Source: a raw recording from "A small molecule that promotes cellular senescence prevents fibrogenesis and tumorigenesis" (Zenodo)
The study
The authors test what ONG41008 does to cultured tumour cells and to disease-related lung fibroblasts, compared with normal cells. Live imaging in the study covers PANC1 pancreatic and PC3 prostate cancer cells, primary prostate epithelial cells and lung fibroblasts.

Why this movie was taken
It appears to be a control recording, one of a set made to follow cultures over days with or without the compound. The cell line is not recorded; human origin is inferred. No test drug is thought to be present (inferred from the label); the paper uses DMSO as its control, but the vehicle here is not recorded. No stimulus is recorded. Greyscale transmitted light, probably phase contrast, of live adherent cells; one field, no fluorescent marker. About 1.32 µm per pixel; field about 1.26 mm wide. 103 frames. Frame interval and total duration are unknown (the paper describes 6-day imaging, unconfirmed for this file), so give time in frames. Whole-field brightness flicker, stronger from about frame 37, and a small field shift between frames 46 and 47 are taken to be imaging artefacts. Made from a compressed MP4, cropped and shrunk, with fixed contrast and no registration.

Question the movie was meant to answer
How do the number, shape, arrangement and condition of the cells change, if at all, over the recording without the test compound?

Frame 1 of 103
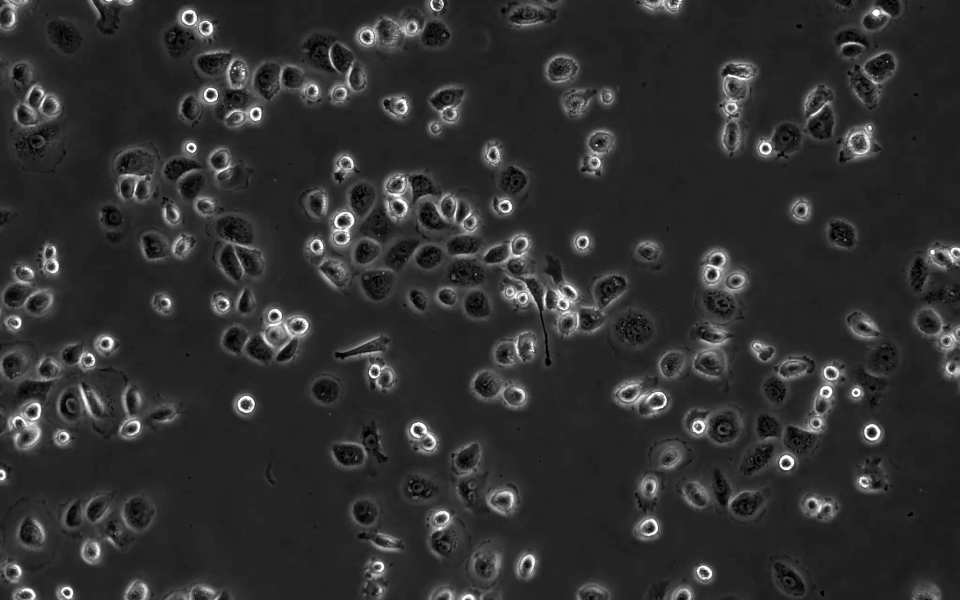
These are live adherent cells, probably human and epithelial-like, though the line is not recorded, growing as a sparse culture with no test drug thought to be present. Such cells grip the substrate through integrin-based adhesions, spread and crawl by actin-driven protrusion, and join neighbours through cadherin junctions. They round up to divide, so unhindered growth should slowly fill the bare substrate. The recording asks how far the population proliferates, spreads and survives on its own, giving a baseline for the compound.

The culture is now well below confluence, with most of the substrate unoccupied. Many cells have flattened and look dark with granular cytoplasm, some ringed by a thin, ragged lamella. The largest island, near the centre, is a loose cobblestone, suggesting cell–cell adhesion, while pairs elsewhere could be recent daughters or chance neighbours. One cell beside that island trails a long, thin process ending in a knob, perhaps a tail still anchored behind a migrating body.

Scattered among them are small, rounded cells with bright phase halos, which report thick, weakly spread bodies. They could be mitotic, not yet spread after plating, or dying; one frame cannot separate these. Their abundance makes mitosis alone an unlikely explanation, and their later fate should decide.

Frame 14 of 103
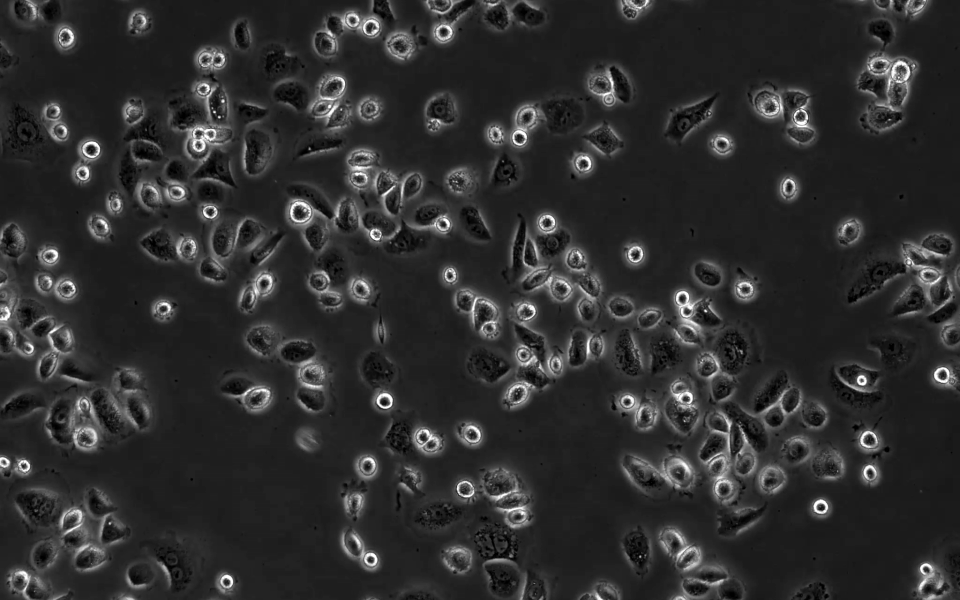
The population is behaving as a motile, loosely cohesive culture. The central island has come apart, its area now split between one group up and to the left and another down and to the right, with open substrate between. Neighbours change between sampled frames, which weakens my earlier cobblestone reading: cell–cell contacts here are probably weak and short-lived, so actin-driven crawling can pull cells apart.

Rear detachment seems to lag behind. Around frames 10–12, a cell at the lower edge of the left group is drawn into a long, thin strand; by frame 14 a small spindle lies isolated there, probably a tail remnant left after the strand broke or retracted, though a very thin cell is possible.

Haloed, rounded cells remain common, but rounding can be reversible. An isolated cell at upper right is round at frames 3, 6, 8 and 12, yet flattened or spindle-shaped at frames 4, 7 and 9–11, so it repeatedly spreads, contracts and stays single. Another isolated ball, in the lower left gap, becomes oval from about frame 7 and is still one cell until a flat neighbour reaches it around frame 10: partial respreading, not division. A cell below the centre already holds two nuclei from frame 1, so nuclear division without separation, or fusion, had occurred earlier. Any population growth is still modest, with much substrate bare.

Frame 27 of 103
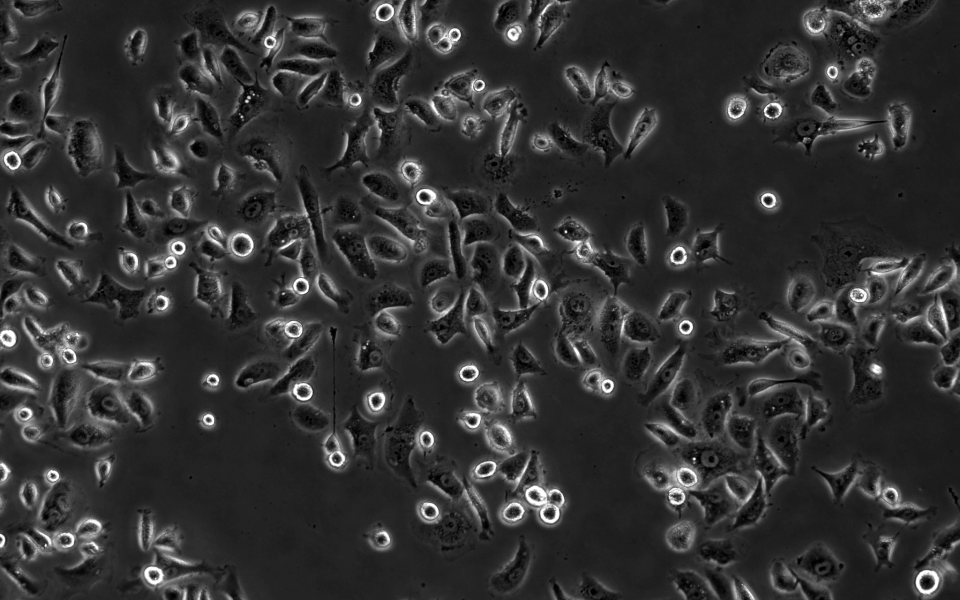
The population is spreading and becoming more crowded: cells covered roughly 29% of the substrate at frame 14 and 39% now. More cells have flattened into polygons and spindles with pointed corners and processes, suggesting stronger substrate adhesion and actomyosin tension between anchored ends. The open substrate between the two central groups has refilled, and cells now form a loose band from upper left to lower right. Cells within it still change neighbours, so this is crowding by motile cells rather than an epithelial sheet. Division probably contributes, but immigration into the field cannot be excluded.

Near the lower left edge of this band, a cell has drawn into a small body on a straight strand roughly 150 µm long ending in a knob, again fitting a tail that stays anchored while the body moves away. The bright ball touching it is a separate cell, already present beside it at frame 26.

Rounded cells persist but are a smaller share. The isolated one at upper right is round in most frames, but flattens at frame 22 before rounding again, so it can still spread and is not simply detached or dying. At the left, one clump is already granular and ragged by about frame 19, suggesting some background death.

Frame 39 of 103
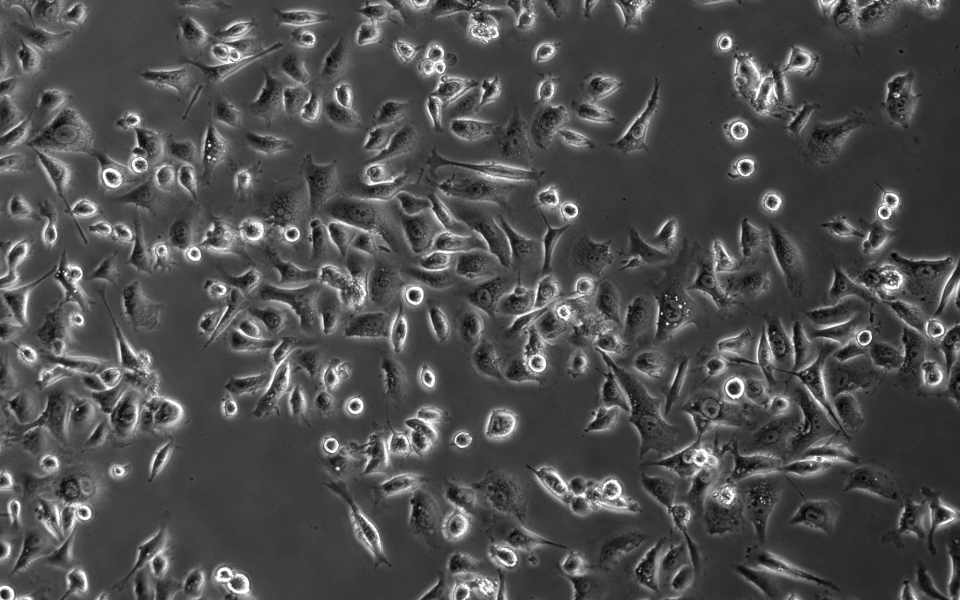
The population keeps crowding its band, with neighbours still exchanging between sampled frames. Elongated and stellate cells have become more common, as expected of crawling cells pulled taut between a leading edge and a slow-releasing rear. The lower central gap is now partly occupied, but the lower left and upper right remain open: cells explore bare substrate without advancing as a sheet. No complete division is resolved, so immigration may still contribute. In the lower central gap, a lone stellate cell clearly holds two nuclei at frames 34–36, so nuclear division without separation, or fusion, is likely in its past.

Some loss runs alongside this. Of the rounded cells clustered below the centre, two apparently stay round as they shift rightward, and by frame 36 one is ragged and blebbed, probably dying. Similar granular clumps lie within the band at frame 39. The isolated cell at upper right stays single: it puts out spikes at frame 32 and a thin skirt at frames 36–38, then rounds again, so its spreading repeatedly fails.

The long tether is gone by frame 28. The ball beside its former end stays round with a flat cell against it; that flat cell could be the tether's owner, respread after its tail released, but its identity is not secure.

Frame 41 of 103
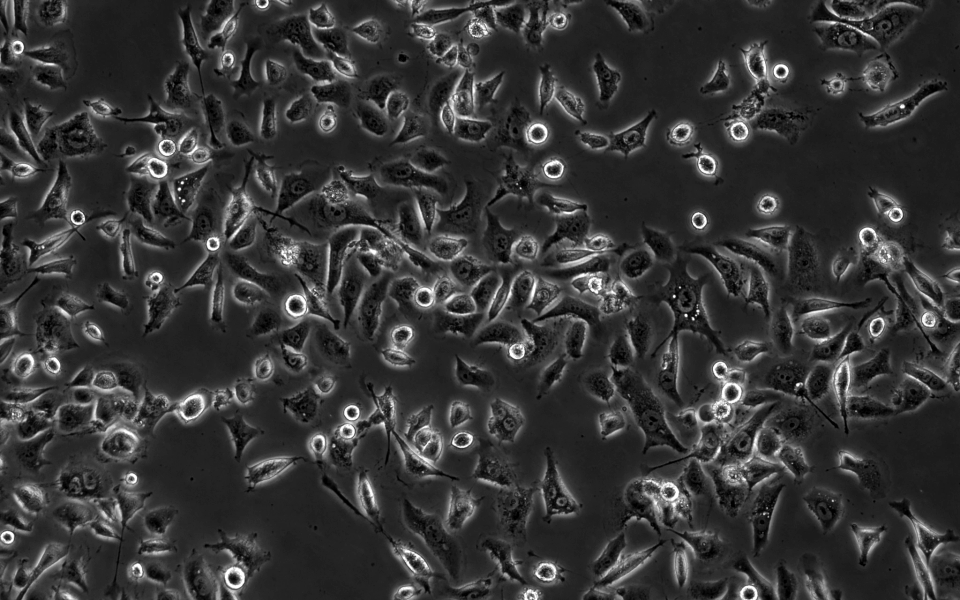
The cells keep rearranging faster than this frame spacing can follow, while a minority stay put. In the upper central band most neighbours are new by frame 41. One cell right of centre can be recognised by its phase-bright granules: it holds its place but changes from broad to stellate, probably as actin protrusion and contraction pull it against fixed adhesions. At the left, a thin, loose chain of cells now bridges the lower left gap, so bare substrate is being crossed by individual cells.

A large, smooth round cell appears left of centre by frame 40 and is still round at frame 41. Mitotic rounding is plausible, but no daughters are visible. The isolated cell at upper right also stays rounded, with a narrow ragged fringe at frame 40, as in its earlier incomplete attempts to spread. Granular material also remains within the band, probably dying cells or debris, while spread neighbours continue moving around it. The darker field is illumination flicker, not a change in cell condition.

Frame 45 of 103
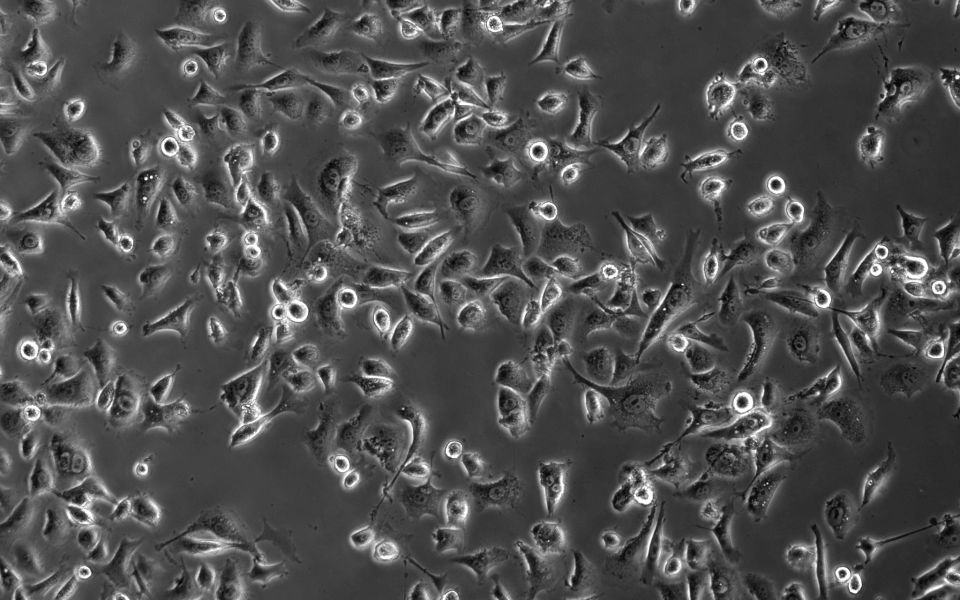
The population remains highly motile, with no clear increase in coverage. Two cells identifiable by their phase-bright granules show how crawling works here. The one right of centre stays stellate to frame 42, draws into a compact body at frame 43, then elongates into a spindle by frames 44–45, as if its adhesions released and actomyosin contracted before it re-extended. The other, at upper left, lengthens and shifts only about 50 µm.

The loose chain across the lower left gap changes members through frames 42–44 and has parted by frame 45, reopening bare substrate. That fits weak, short-lived contacts.

The large round cell left of centre, which I thought might be mitotic, is still round at frame 45 without visible daughters while its neighbours turn over, so ordinary mitosis now looks less likely than stalled division or poor attachment. Nearby granular clumps become looser, probably dying cells breaking up; uptake by neighbours is possible but unresolved.

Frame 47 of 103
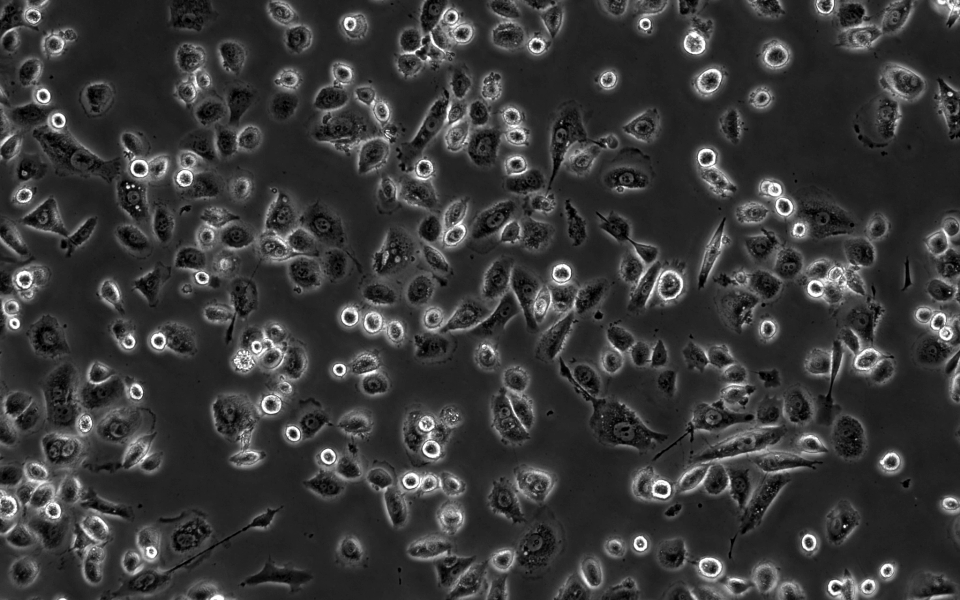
The whole population abruptly retracts its processes. Through frame 46 the cells are still spindle-shaped and stellate, with long tails; by frame 47 most have become compact ovals or haloed balls, pulling away from neighbours and opening the crowded band, and cell coverage falls from about 51% to 45%. Cells this motile normally reshape one by one, so synchronous rounding points to a shared disturbance rather than mitosis. The field shifts by about 12 µm in the same step, so handling, such as a medium change or cooling, is my best guess, though none is recorded.

Underneath, protrusion probably stalled while actomyosin contraction outpulled weakened adhesions; in HeLa cells, partial loss of adhesion is enough to trigger such ROCK-dependent interphase rounding, with retraction fibres left behind (PMC10165398). Small dark fragments and thin strands left on the substrate fit torn tails. Adhesion is not lost outright: many cells stay flat with clear nuclei, the granule-marked cell at upper left holds its place, and a spindle bundle at lower right remains stretched. A heavily blebbed ball lies near the earlier large round cell's site, but a broad cell that has lost most of its halo sits there too, beside what look like the same two small balls, so the large cell may have flattened rather than died. Lower coverage here mainly reflects retraction; cell loss is unproven.

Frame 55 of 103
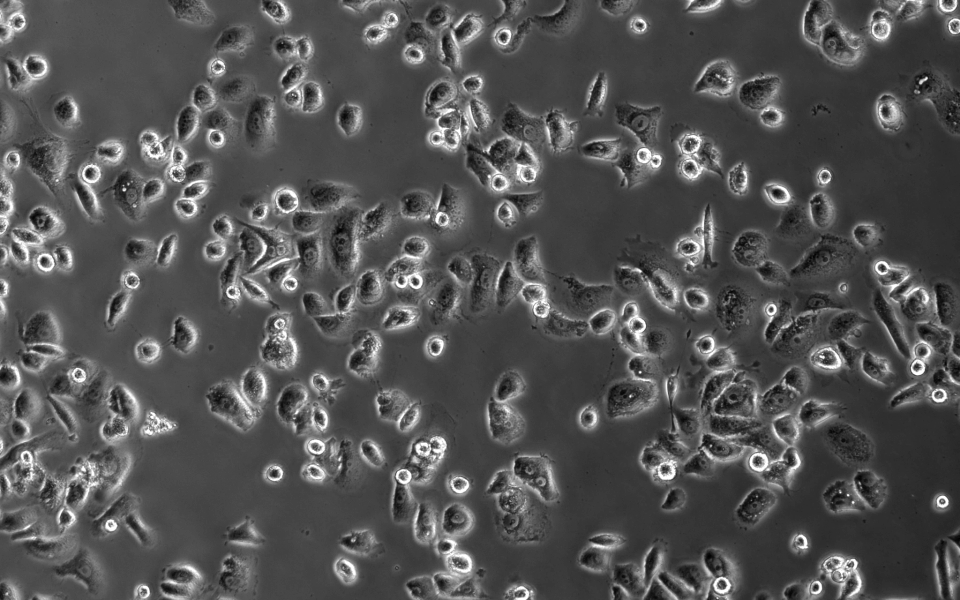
The population first contracts further and slows, then begins to recover, so the disturbance was probably reversible and most cells stayed viable. Coverage keeps falling, from about 45% at frame 47 to 41% at frames 51–52, before rising again; haloed cells become more numerous. Cells also barely move just after the rounding: recognisable patches shift about 7–8 µm per frame over frames 47–49, against roughly 20 µm before it, and are speeding up again by frame 55. Compact shape and slow crawling together resemble the first frames of the recording, as if protrusion and traction had been reset.

The left-central group opens up around frame 51, then gathers by frames 54–55 into a patch of broad, polygonal cells, several with clear nuclei. At lower right, the spindle bundle shortens from frame 48 and by frames 52–54 becomes a nest of packed, polygonal cells, suggesting tension along it relaxed as cells rearranged. The granule-marked cell at upper left still holds its place.

Death continues in the background: the blebbed ball's site keeps a shifting granular clump, and a ragged, fragment-like mass lies to its left by frame 55. A small rounded pair at frames 54–55 could be daughters, but no division is resolved. Wide bare gaps remain.

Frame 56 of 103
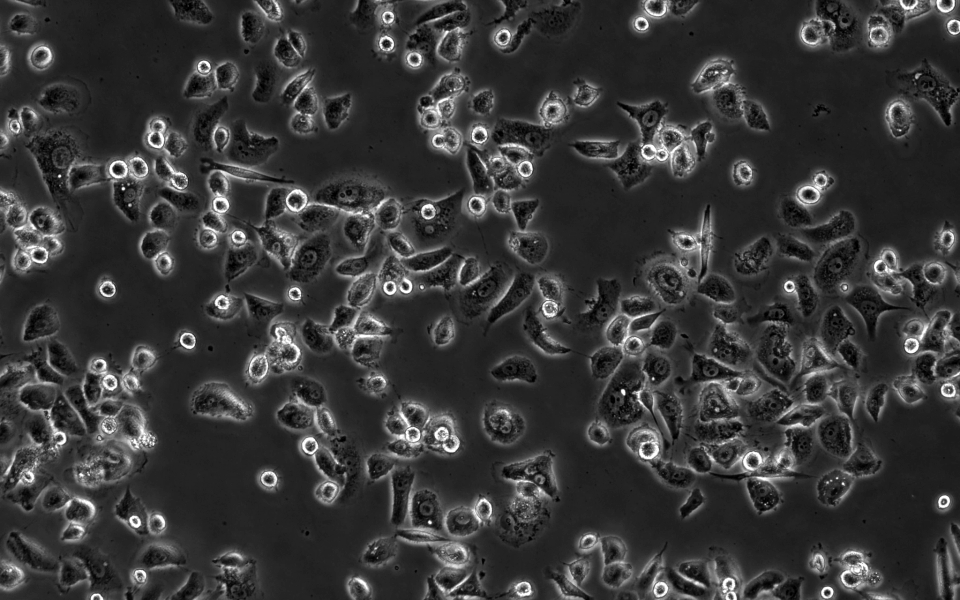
The population continues to recover: cells are again spreading and polarizing, and long processes are returning. Several compact ovals near the upper left give way to flatter, angular cells, and a spindle over 100 µm long now lies among them, absent there at frame 55. A stellate cell stretches at the edge of the lower right nest, whose cells also pack more broadly. Actin protrusion and firmer adhesion probably let contractile tension draw out tails again. The darker field is flicker.

Recovery is uneven. The granule-marked cell keeps its site but narrows as two haloed cells settle against it. In the open gap below, two cells stay joined by a thin strand: the right one now looks rounded and the left slightly flatter, if identities hold, so a retraction fibre or adhesive link survives the shape change.

The blebbed clump persists. The lower left group's margin now reaches the ragged dead mass, but contact alone does not show engulfment. No division is resolved.

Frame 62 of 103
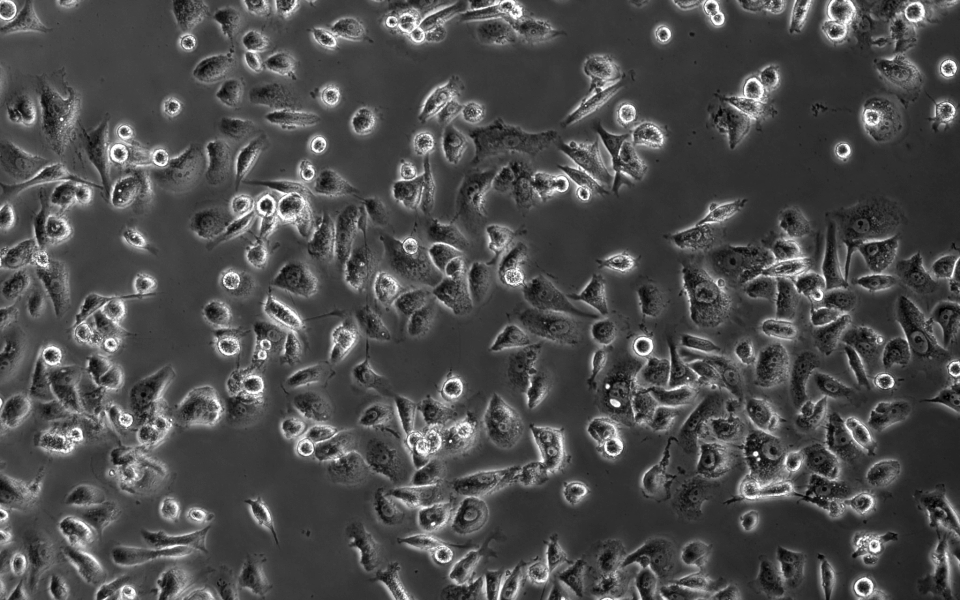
The population has largely regained its pre-disturbance form: many cells are again spindle-shaped or angular with drawn-out tails, so protrusion and traction are working. The lower right nest loosens and spreads upward, while cells from the central band move toward it and partly bridge the gap between them. This looks mainly like redistribution and respreading; some growth is possible, but no division is resolved.

Motility differs between cells. The granule-marked cell at upper left, and a broad, ragged-edged cell in the upper centre seen from about frame 58, hold their sites while smaller neighbours come and go, probably because wider adhesion slows them.

A large, smooth round cell in the left-central band also stays put through every frame while its neighbours rearrange. Such persistence argues against ordinary mitosis and suggests arrest or poor spreading. The blebbed clump lasts until frame 61, but by frame 62 only a few small beads remain near its site, consistent with a dying cell breaking up or detaching; uptake by neighbours is unproven.

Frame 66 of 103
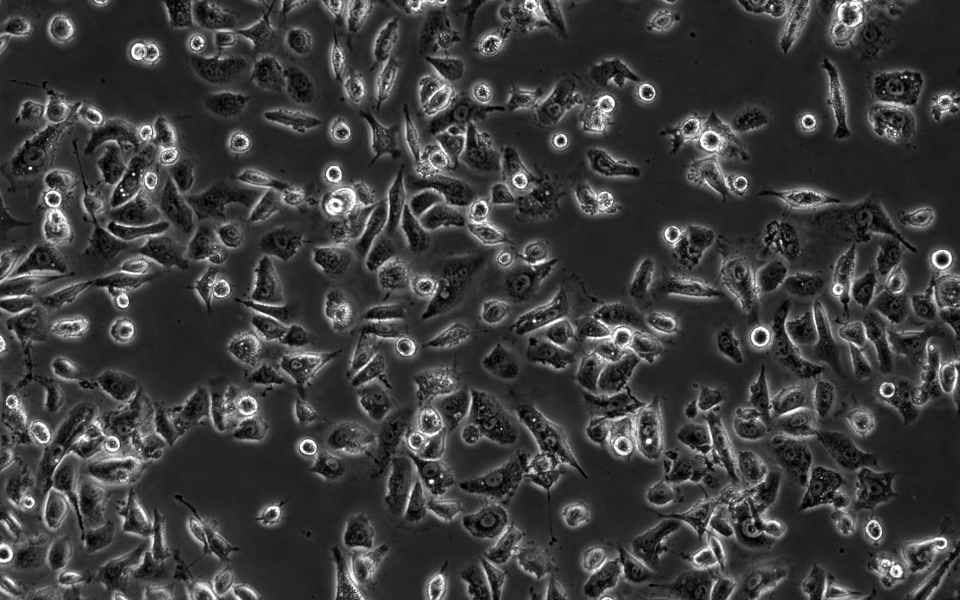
The population has moved past recovery: cells are crawling and stretching strongly again, with many spindles and stellate forms. Coverage, about 54%, now slightly exceeds its level before the abrupt rounding. The central and right-hand groups nearly join, and single cells enter the upper right clearing, although the lower left gap stays open.

Rounded cells seem partly to be passengers. One granular ball crosses roughly 150 µm of the central gap, beside a spread cell in each frame; probably it is a dying cell stuck to, or being taken up by, a crawling neighbour. The upper right ball likewise moves within a changing group of flat cells. So rounded cells can shift without crawling themselves.

The large round cell in the left-central band no longer stays put. It drifts right with a rounded neighbour, and at frames 65–66 the two form one body with nested rings. The inner ring changes place between those frames, so one cell lying over the other is likelier than engulfment.

A tight pair of round cells at upper left in frame 66 might suggest division, but at frame 65 a ball already leans on a spread cell there. The spread cell probably rounded up beside it, so this pair is not good evidence of cytokinesis.

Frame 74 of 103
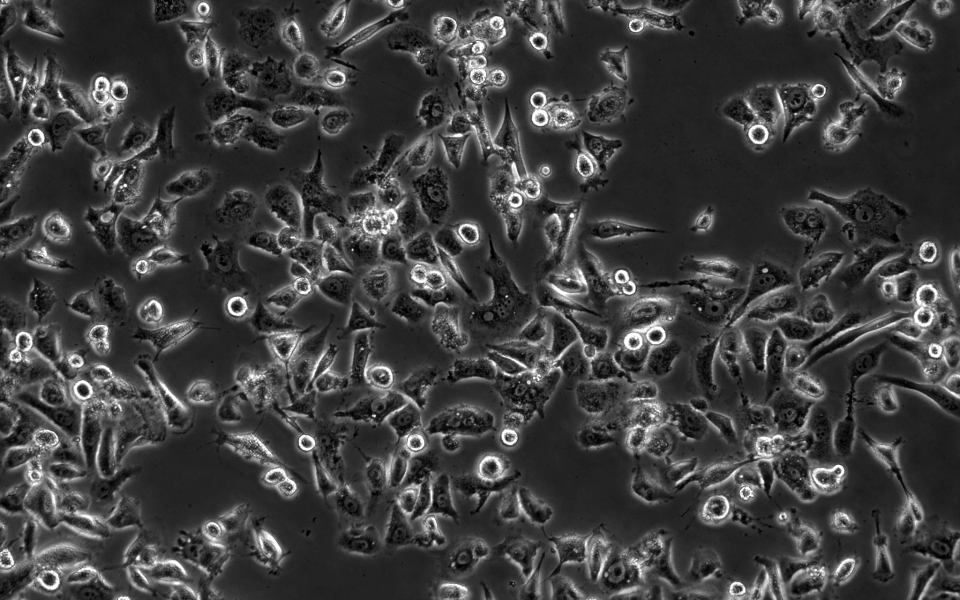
The population keeps crawling and rearranging, and its central and right-hand groups now join into one loose band with long, partly aligned spindles at the right, where crowding or neighbour contact may guide cells. The upper right clearing and lower left gap persist, so the cells still do not advance as a sheet.

The large round cell in the left-central band separates again at frame 67, with two small balls sitting outside its ring, so the nested look was overlap rather than engulfment. One of those balls seems to break into bright beads at frame 68. The large cell keeps its big ring to about frame 72, and at frames 73–74 only a smaller ring, about half as wide, remains among beads. That suggests neighbouring rounded cells dying one after another and sticking together.

Rounded cells increasingly sit in pairs and clusters, and such pairs form by meeting. Right of centre, two balls about 130 µm apart at frame 69, each beside a different spread cell, converge and touch by frame 74. Near the centre, two others lie close at frame 67 and touch from frame 69. A touching pair is therefore weak evidence of division. Nearby, a broad, flat cell bends into a crescent with a long tail, still well adhered.

